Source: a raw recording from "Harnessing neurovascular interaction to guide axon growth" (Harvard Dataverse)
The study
The authors grow microvessels from human brain endothelial cells (hCMEC/D3) and brain vascular pericytes in collagen/hyaluronan gels inside microfluidic devices. One part tests their barrier by perfusing 4-kDa FITC-dextran through the gel, outside the vessels, with or without thrombin.

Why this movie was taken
It is one field of many from the barrier assay, inferred to be a May 2017 pilot (device 5, about day 6). Culture condition is unknown; no thrombin is mentioned for this file. Live cells, one confocal plane, one grey 488 nm channel showing both GFP pericytes (bright cells) and dextran (diffuse); endothelial cells are unlabelled. Regions without dye look dark; a lumen need not be present. 1.24 µm/pixel; 203 frames over 132.8 min, every 30 s, about 40 s from frame 128, with pauses between joined files (e.g. 5.5-8.4, 34.9-40.2, 70.1-78.8 min). Pump rate: unknown at first, 1 µL/min from frame 67, 3 µL/min from frame 128. Perfusion onset is unrecorded. Fixed contrast, gamma 0.7, not registered; drift can move cells out of plane. Abrupt view changes at frames 159, 160, 162, 163, 174, 175, 196, 197 and horizontal seams are artefacts.

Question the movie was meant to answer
How does dextran fluorescence change over time and across the field during perfusion, and does it differ between the gel and any cells or lumens?

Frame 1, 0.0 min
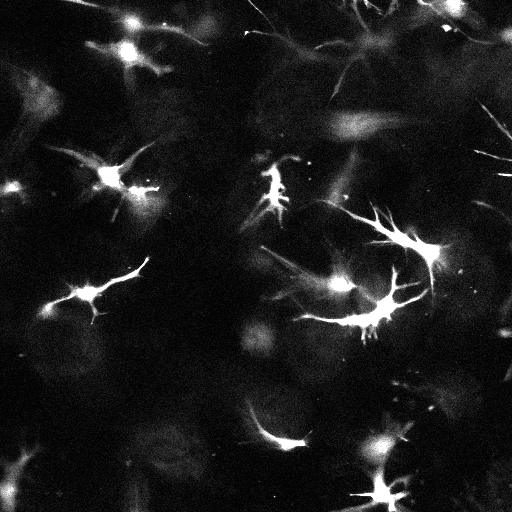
The system is a simplified brain microvascular tissue: endothelial cells and pericytes share a collagen/hyaluronan gel through which fluid is pumped. Brain endothelial cells can enclose lumens and seal their borders with tight junctions, and in vivo pericytes lie against the vessel wall, where their signalling and matrix deposition help to tighten it. The assay challenges the barrier from outside: 4-kDa dextran is small enough to pass through the gel's pores by flow and diffusion, so a sealed vessel should stay dark while the surrounding gel brightens, and a leaky one should fill.

At this point the gel holds little or no detectable dextran, because the space between cells is near black and nearly all the signal is pericyte GFP. The pericytes are well spread in three dimensions, with compact bodies, long tapering processes and short side branches; the hazy shapes are probably cells above or below the plane. Several processes arc, including those of the two neighbouring cells in the close-up, as if following a curved surface. That could be an unlabelled vessel wall, but pericytes in gel alone can also bend, and without dye a lumen cannot be told from matrix. This frame therefore serves as a pre-dye baseline.

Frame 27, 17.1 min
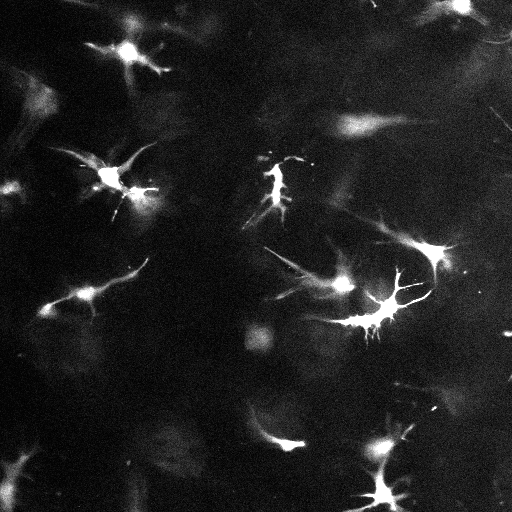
Tracer is now entering the gel. The space between cells stays near black for roughly the first 8 minutes, then brightens, most strongly beyond the arcing pericyte pair and least around the pericytes on the opposite side. The rise reaches the quarter of the field beyond the arcing pair at about 9 min, the next quarter at about 10 and the third at about 11.5, and has only just begun in the farthest quarter. This is a broad, soft-edged wave that slows as it crosses, as 4-kDa dextran would produce by spreading through the matrix pores from one side. The slowing favours diffusion, but slow interstitial flow could add to it.

No sharply bounded region has yet stayed dark within the brightening gel, so no sealed lumen is evident, including beside the arcing pair. The dye is still too faint to rule one out.

The pericytes keep their overall layout. One arcing cell's long process fades and a branched cell nearby disappears, while the processes of the pericyte between the arcing pair sharpen. These opposite changes suggest the gel is shifting through the focal plane, perhaps swelling or settling, rather than the cells retracting.

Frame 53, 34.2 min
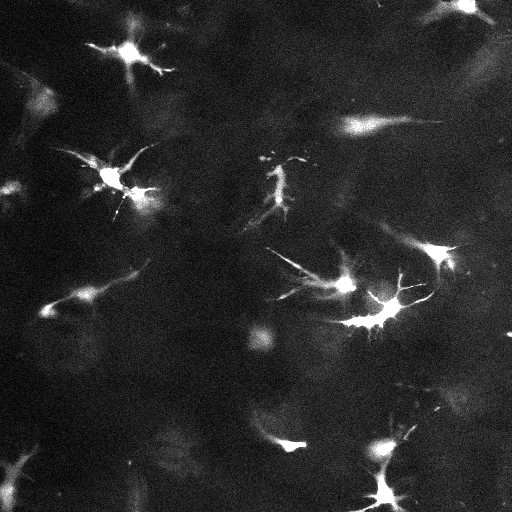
Dextran keeps loading the gel. The matrix brightens slowly and steadily, still most beyond the arcing pericytes, but the far side is now rising too, so the gradient persists while the whole field fills. No sharp front crosses the gel. Small dextrans in dilute gels typically diffuse at around 100 µm²/s, so diffusion alone could cover several hundred micrometres in tens of minutes, and strong interstitial flow need not be invoked.

The space enclosed by the arcing pair looks slightly darker than the gel just beyond it. Dye exclusion by a lumen is possible, but the patch has no clear wall and lies on the gradient, so it says little about barrier function yet.

The process linking the arcing pair fades, and the upright pericyte nearby dims, while the thin process of the hazy elongated cell becomes clearer. Cell bodies hold their arrangement, with a small shared displacement, so continued gel drift through the focal plane is likelier than retraction or loss of contact.

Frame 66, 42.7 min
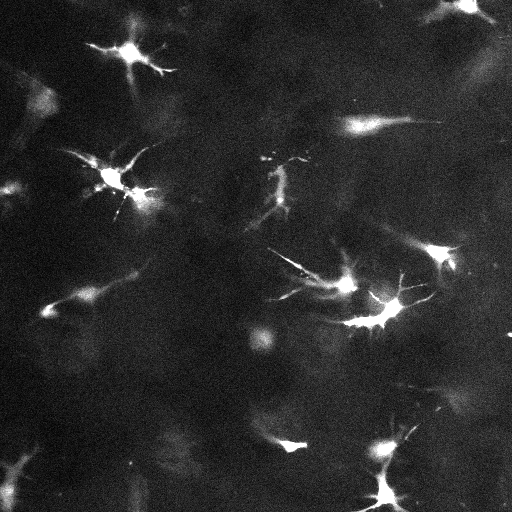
Dextran loading continues but is slowing. Over some 6.5 minutes the matrix signal rises by about an eighth, at roughly 60% of the preceding interval's rate, and still without a front. The gel beyond the arcing pericytes stays brightest and the opposite side darkest, so the gel has not equilibrated. A falling rate with a persisting gradient is what diffusion from one side would give as the matrix fills, although a weakening supply could look the same.

The gel enclosed by the arcing pair still merges into its darker surroundings without a distinct wall. A sealed vessel should stand out more as the gel around it fills, so the case for a lumen here has not strengthened, though contrast remains low.

The pericytes neither migrate nor round up. The upright cell's fine side branches and the curved tail of the lower pericyte blur, while the downward process of the star-shaped cell sharpens. With cell bodies nearly fixed, this again favours slow gel movement through the focal plane over process remodelling.

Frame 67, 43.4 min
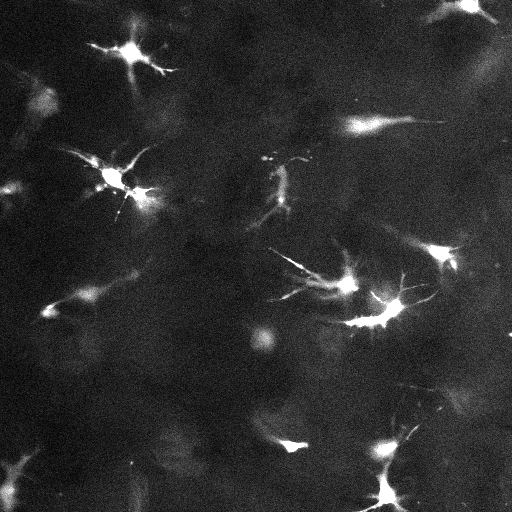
Dextran keeps entering the gel across a recording pause of about five minutes, and the switch to the recorded 1 µL/min pumping falls within that pause. The matrix signal rises by about a tenth, slightly faster than just before, with the side beyond the arcing pericytes still brightest and the opposite side darkest. No dye front appears, so the pump change has brought at most a modest acceleration so far, and two views cannot tell whether added flow or supply is responsible.

The pericytes shift together by only 1 to 1.5 µm in nearly the same direction, keeping their spacing and most of their branches. Cells do not crawl in unison, so the gel is probably being carried or slightly strained, although stage drift would look similar. Slight fading of fine side branches fits a small focal change rather than retraction.

The space between the arcing pair still has no sharp dark boundary, so it gives no new evidence of a sealed lumen.

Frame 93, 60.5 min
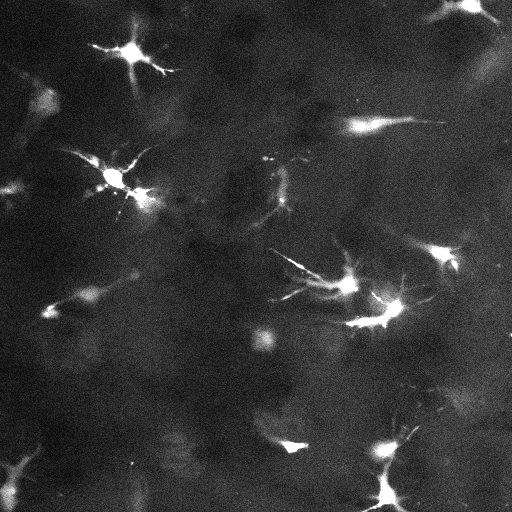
Dextran keeps accumulating in the gel, faster than just before the pump change, and its distribution is becoming patchy. Over about 13 minutes of the recorded 1 µL/min pumping, the matrix brightens by about a quarter, without a front, at some 1.6 times the rate of the last minutes before the change. Diffusion toward equilibrium should slow, so added flow or a stronger supply probably contributes. The side beyond the arcing pericytes still leads.

Several soft-edged regions lag behind: beside the upright pericyte, near the blunt end of the elongated cell, below the arcing pair and below the round hazy cell. They stand out progressively as the gel fills, as dye-excluding structures should. Unlabelled endothelial cords or vessels, partly out of the plane, are plausible, and the upright pericyte lies along one such edge. However, without clear walls, denser matrix or shading by overlying cells could look similar, so these are candidates rather than proven sealed lumens.

The pericyte bodies stay put apart from a slight shared shift. The lower arcing cell's fine branches and the hazy cell's thin process fade, while the star-shaped cell's downward process persists, which again favours gel drift through focus over general retraction, although local pruning or bleaching could contribute.

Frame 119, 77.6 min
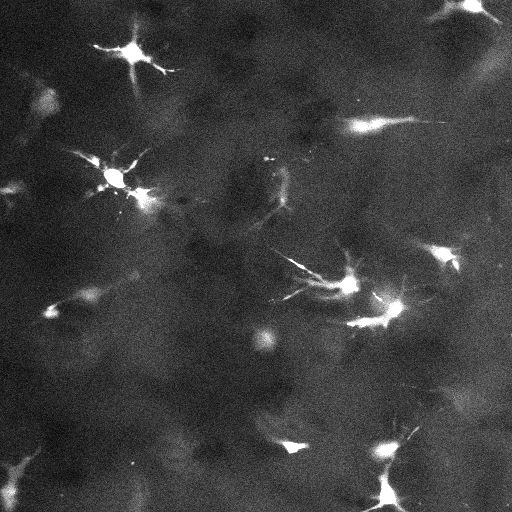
Dextran keeps filling the gel while the same regions lag behind. The matrix brightens by more than a quarter over about 13 minutes with no sign of slowing and no front, including parts of the far side around the hazy elongated cell, yet its upper part stays darkest, so the supply gradient persists. The shaded zones beside the upright pericyte and near the elongated cell's blunt end keep their places and stand out a little more, and a small dark spot is now clearer beside the branched pericyte. Fixed position with growing contrast fits dye-excluding bodies, probably unlabelled endothelial cells or cords. Soft edges still leave sealed lumens, dense matrix and out-of-plane shading unresolved.

The pericytes shift slightly together. The lower arcing cell's fine branches fade while the upright cell's lower process reaches further into view, again favouring gel drift through focus.

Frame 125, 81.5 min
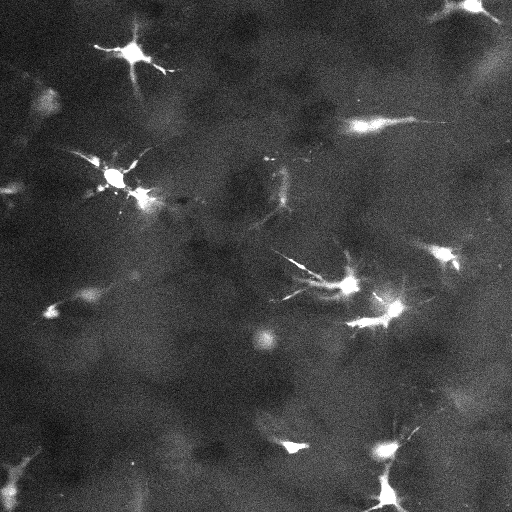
Dextran loading continues without slowing. The interval covers only about 3 minutes, still under 1 µL/min, so the change is hard to see, but the matrix signal rises by about 8%, at least as fast as over the previous 13 minutes. The gel beyond the arcing pericytes remains brightest and the far side darkest, with no advancing front. The matrix has therefore neither equilibrated nor reached a plateau.

The shaded zones beside the upright pericyte, near the elongated cell's blunt end and below the arcing pair stay dark relative to the gel and do not shrink. Their stability fits unlabelled cells or cords excluding dye, but dense matrix or shading would persist too, and no wall marks a sealed lumen.

The pericytes hold their positions and main processes. Only very faint fibres vary, some dimming and others sharpening, so slight focal drift is likelier than coordinated retraction.

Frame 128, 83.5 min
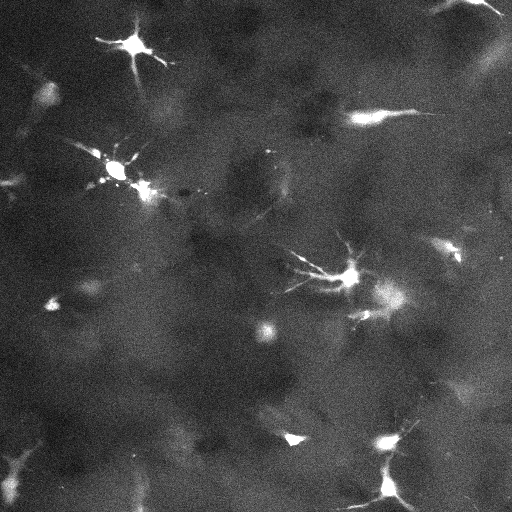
The tissue moves abruptly as one body, while dextran goes on loading across a long recording pause. In a single step within 30 seconds, early in the interval, all the pericytes shift 5-7 µm in the same direction, keeping their spacing. The lower arcing cell's body turns hazy and the upright cell fades, while processes on the star-shaped and upper arcing cells sharpen. Retraction could not be so synchronous, so the gel or stage probably moved, sideways and in depth. A further 3 µm or so accrues during the pause of nearly nine minutes that follows. The switch to 3 µL/min falls in that pause, after the jump, so the pump is not a clear cause of it.

The matrix brightens by about 12% over the whole ten minutes or so, at much the same pace as before, with no front.

The shaded zones beside the upright and elongated cells, and the dark spot beside the branched pericyte, travel with the cells. They therefore belong to the tissue rather than to fixed uneven illumination, which supports dye-excluding bodies, though dense matrix or overlying cells would move too. No wall shows a sealed lumen.

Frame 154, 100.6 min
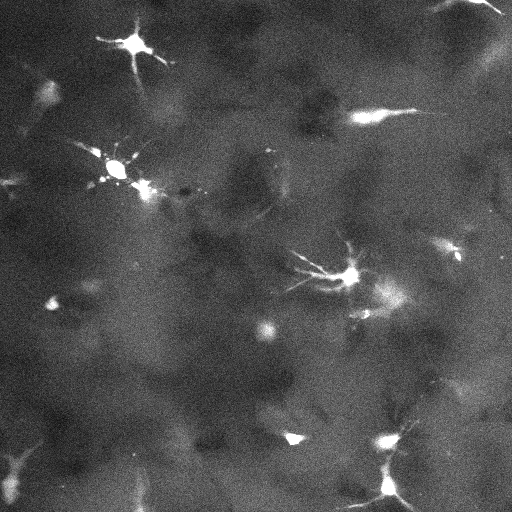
Dextran loading continues at an unchanged pace under 3 µL/min. The matrix brightens by about a fifth over 18 minutes, at practically the same rate as under 1 µL/min, and no front or surge follows the rise in pump rate. The gradient across the field persists but is easing. Either little of the added flow reaches this gel or supply concentration is limiting, so the pump rate does not set loading here.

The shaded zones beside the upright and elongated cells keep their places relative to the cells and stay at about 65% and 45% of the surrounding signal. Their own signal rises almost in step with the gel, so they are not wholly dye-free in this view: out-of-focus dye probably adds light, or a little tracer enters. Darker patches also become easier to see below the arcing pair and around the lower pericytes, including beside their fine processes. Unlabelled endothelial cells or cords excluding tracer are plausible, but focal drift could also bring patches into view, and without walls they remain unproven lumens.

The pericyte bodies stay fixed apart from a shared shift of about 1 µm. The branched pericyte's process shafts dim, leaving beads of GFP. Beading can accompany process degeneration, but processes dim elsewhere too while a fine process above the lower pair sharpens, so fragmentation and defocus cannot be separated here.

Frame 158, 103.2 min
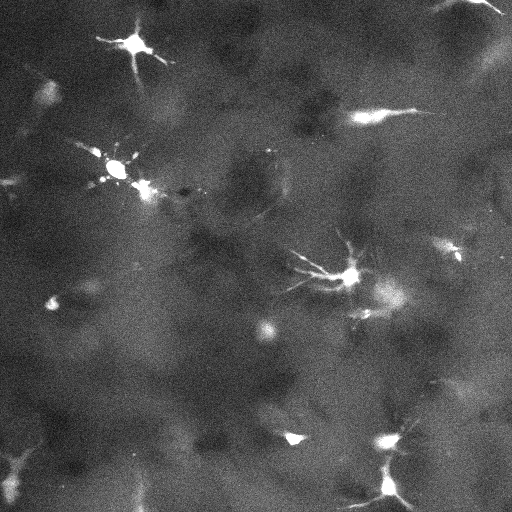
Dextran distribution is close to steady over these two and a half minutes, about 20 minutes into the recorded 3 µL/min pumping. The gel beyond the arcing pericytes stays brightest and the far side darkest, with no front. The matrix signal gains only about 2%, no more than the slow loading already under way would add over so short a time.

The dark zones beside the upright and elongated cells keep the same contrast with the gel around them, as does the soft shaded band running from the pericyte between the arcing pair toward the elongated cell. Unchanged contrast fits cells or dense matrix that exclude or dim tracer, but neither region has a wall, so barrier function remains untested here.

The pericytes hold their positions to within a fraction of a micrometre in the clearly focused cells, and no process is visibly lost or extended.

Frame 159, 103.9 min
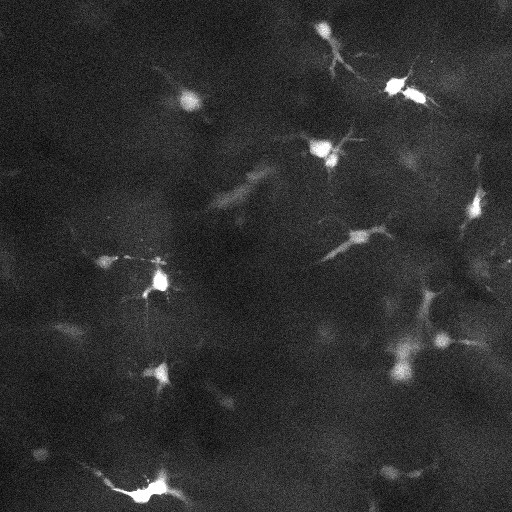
The recording has jumped to another depth or part of the gel, so this interval shows no tissue response. The arcing pair, star-shaped, elongated and branched pericytes are all replaced within 40 seconds by cells in an unrelated arrangement, far too fast for migration or remodelling.

The matrix signal here is less than half that of the previous view. Clearance is an unlikely explanation, because diffusion would need many minutes to empty dextran from gel hundreds of micrometres across. This level has probably received less tracer, or less light is collected from it. The gel is brighter on the same side that led the loading, and a straight-edged brighter band lies where one lay below the branched pericyte. A shared lateral pattern modestly favours a change of depth over a sideways move. No walled dark region marks a lumen.

The new pericytes also have tapering, branched processes. Several bodies lie close together, possibly as touching neighbours or recent daughters, and a beaded strand runs between two others. Beading could be process damage or uneven focus. The loading trend cannot be continued from this view.

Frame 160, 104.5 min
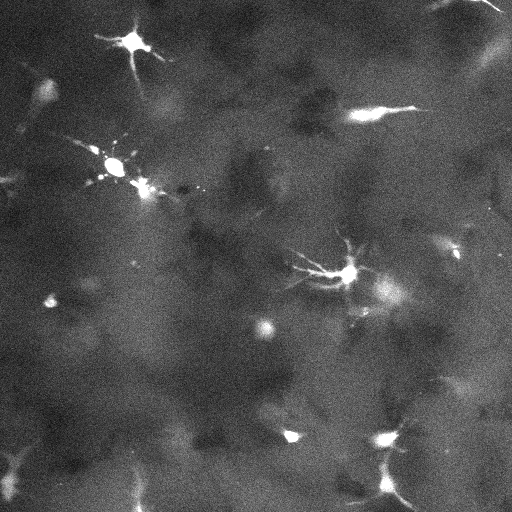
The recording has returned to the original field, so these 40 seconds record no tissue response. The star-shaped, branched and elongated pericytes, the former arcing group and the lower cells all lie within about 4 µm of their places at 103.2 min, and the matrix signal is the same to within 1%. The brighter matrix is therefore not a burst of dextran entry, and the dim view was not clearance. Gel levels differ in tracer signal at nearly the same time, through unequal supply or light collection.

Dextran is clearly patchy in this gel. Many irregular regions are darker than the matrix, including a compact one at the blunt end of the elongated pericyte. Cell-scale patches among dye-filled gel suggest unlabelled endothelial cells or cords excluding tracer. Their edges are soft and no continuous wall encloses them, so sealed lumens remain unproven, and dense matrix or shading is possible.

The pericyte between the arcing pair fans several intact processes to one side, whereas the branched pericyte's compact body is ringed by separate bright beads. Its processes were continuous at 0.0 min and knobbly by 60.5 min, so the beads have arisen during the recording. That resembles process fragmentation in a stressed or dying cell, though processes crossing the plane could also look like dots.

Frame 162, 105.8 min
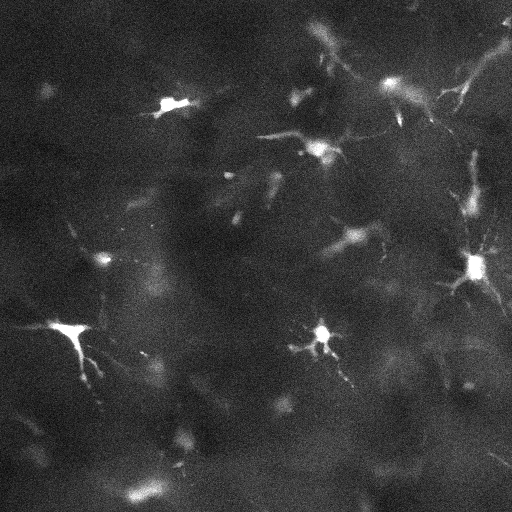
Over the first 40 seconds, the patchy gel holds steady. Its dextran level does not visibly change, the dark region at the elongated pericyte's blunt end keeps its contrast and place, and the beads around the branched pericyte's compact body keep their arrangement. Persistence over so short a time fits cells or dense matrix excluding tracer, but cannot test a barrier.

The recording then jumps away again, so replacement of all the pericytes is not migration, and the darker matrix is not dextran washing out. Several pericytes recur from the dim view at 103.9 min, sideways by only about 5 µm but in different focus, so this is the same site seen at a slightly different depth. The gel is about a quarter brighter than in that first dim view, which fits tracer signal varying with depth, through unequal supply or light collection.

These pericytes are mostly branched and spread. One lower cell has a process broken into beads toward its tip, either local degeneration or a fine process weaving through focus. Soft dark areas near the upper cells and across the centre lack walls, so no sealed lumen can be identified.

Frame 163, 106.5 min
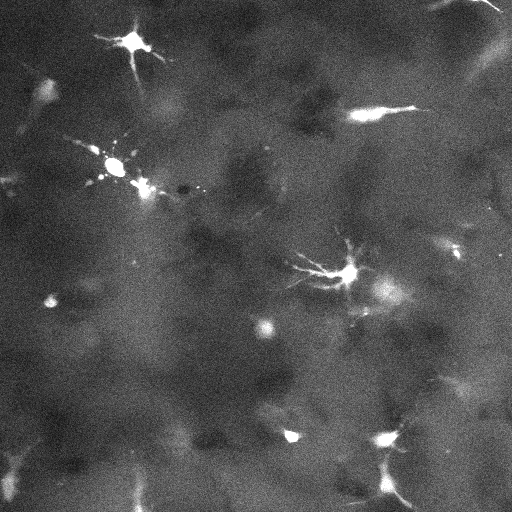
The recording has returned to the original field, last seen seconds before the jump, so the exchange of pericytes and the brighter matrix are not migration or a dextran surge. The one-sided fan of processes between the former arcing pair, the elongated pericyte and the bead-ringed branched cell are all back in place. Dextran could hardly leave and refill this much gel within 40 seconds, which supports the view that gel depths differ in signal.

The tracer distribution is still patchy, with the dark area still at the elongated pericyte's blunt end. The small, more sharply edged dark spot persists beside the branched pericyte and its close neighbour, the beaded pair. An intact unlabelled cell would exclude dextran this way; a tiny lumen is possible, but no wall identifies one.

The beads persist around the compact body, while the fan-shaped pericyte keeps continuous processes. This contrast makes local process fragmentation more plausible, perhaps in a stressed or dying cell, although processes weaving through focus could still look beaded. No new fragmentation is evident.

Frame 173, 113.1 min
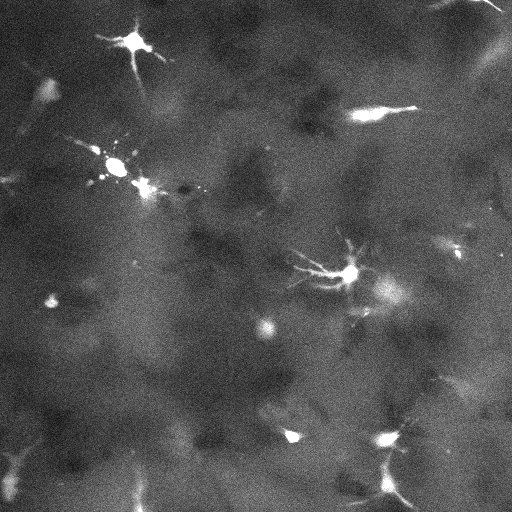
The field is close to steady over about seven minutes at 3 µL/min. The matrix gains only about 3% in dextran signal, some three times slower than earlier under this pump rate, so loading is nearing a balance between supply and loss. The dark areas by the elongated pericyte's blunt end, above the fan-shaped cell and beside the beaded pair neither spread nor lose contrast. At about 100 µm²/s, 4-kDa dextran should cross the small spot, about 17 µm wide, in seconds and the larger patches in a minute or two. These are therefore probably not open gel waiting to fill: something excludes tracer, such as unlabelled cells, or dims it, such as dense matrix or overlying cells. The spot's width suits a single cell. A sealed lumen would also stay dark, but none shows a wall.

The pericytes shift together by about 1 µm. The fan-shaped cell's outermost tips and the beaded pair's trailing process fade, favouring slight focal drift over retraction. The beads keep their arrangement, so fragmentation of that cell's processes is not visibly advancing.

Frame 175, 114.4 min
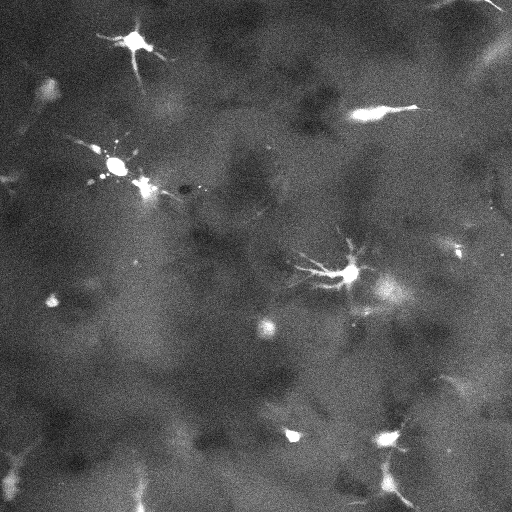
The field stays essentially steady over nearly three minutes at 3 µL/min, which include a two-minute recording pause and a brief jump to the dimmer depth seen before. That jump records no tissue response. Dextran in the matrix gains only about 3%. The dark areas at the elongated pericyte's blunt end and above the fan-shaped cell keep their contrast and do not spread, and the small spot beside the beaded pair keeps its edge, still fitting an unlabelled cell that excludes tracer.

The trailing process of the beaded pair, which had faded by 113.1 min, now reaches some 30 µm beyond the cell again. Process growth normally takes far longer than this, so the fading was defocus rather than retraction. The whole group shifts together by about 1 µm, while other faint tips blur, as slight gel or stage drift would produce.

The beads around the compact body keep their pattern, so fragmentation is not advancing. A thin curved dark line at the region's margin is slightly clearer, perhaps an edge-on endothelial sheet or a matrix seam, but it encloses no lumen.

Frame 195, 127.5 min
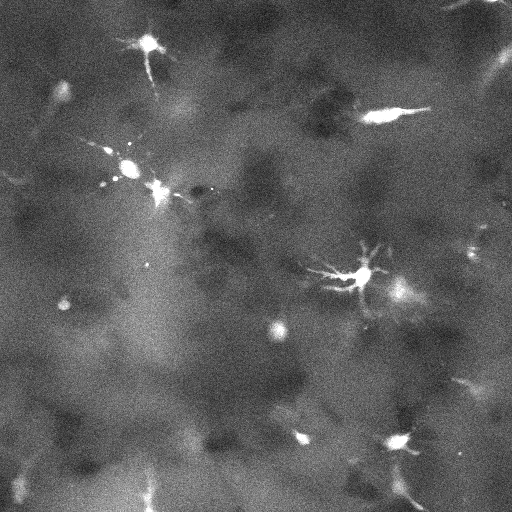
A second wave of dextran enters the gel from the opposite side. For the first nine minutes or so the matrix signal holds or dips slightly; then, from about 120-122 min, the side that had loaded last brightens, ending more than half brighter, while the gel beyond the arcing pericytes ends about a tenth dimmer. The original gradient has therefore reversed. The rise starts at the far side and spreads inward, which focus drift alone would not produce, and three other fields of the same device also begin to surge between about 116 and 121 min. A change in supply or flow path through the device is likely; pumping is still recorded as 3 µL/min, so its cause is unknown.

The clearly focused pericytes also move the same way by some 12-16 µm, mostly in two episodes near 117-119 and 125-127 min. Migrating cells would not keep step. Gel strain from altered flow or pressure is plausible, though stage or device drift could look similar.

The dark patch by the elongated pericyte and the small spot near the beaded pair travel with the cells. They stay at about 45% and 40% of the surrounding signal while brightening with it, so tracer is still excluded or shaded there, with some light from dye above or below.

The fan-shaped cell's downward process sharpens while the star-shaped cell's side processes fade, favouring a depth shift. Several tiny beads around the compact body also disappear, more likely by loss of focus than clearance.

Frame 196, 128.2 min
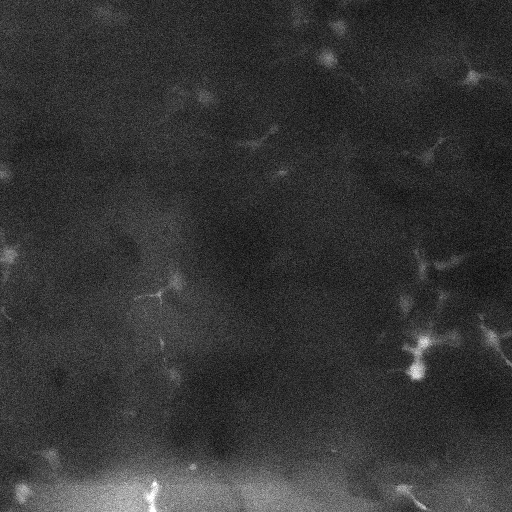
Most of this image shows another depth of the gel, so the dimmer matrix is not dextran washing out and the new pericytes have not migrated in. The strip along the lower margin still shows the usual level, because its upright process and the tail of the lower pericyte sit almost where they were. That strip is slightly brighter than the same gel at 127.5 min, as continued entry of the second dextran wave would give, but the step to the dim area is a change of view and not a tracer front. Brightness falls smoothly out of the strip and the cells are not smeared sideways, which favours a change of depth over a lateral move. Tracer signal differs with depth, through less light collected or less dextran present.

In the dim gel, two pericyte bodies are joined by a short bridge, either neighbours in contact or recent daughters. The cells resemble those in the view at 103.9 min, displaced about 19 µm sideways, much as the pericytes of the usual level have moved since then. Two depths of one gel have therefore probably shifted together, as carriage of the whole gel or stage drift would produce. Soft dark areas lack walls, so no lumen or barrier response can be read.

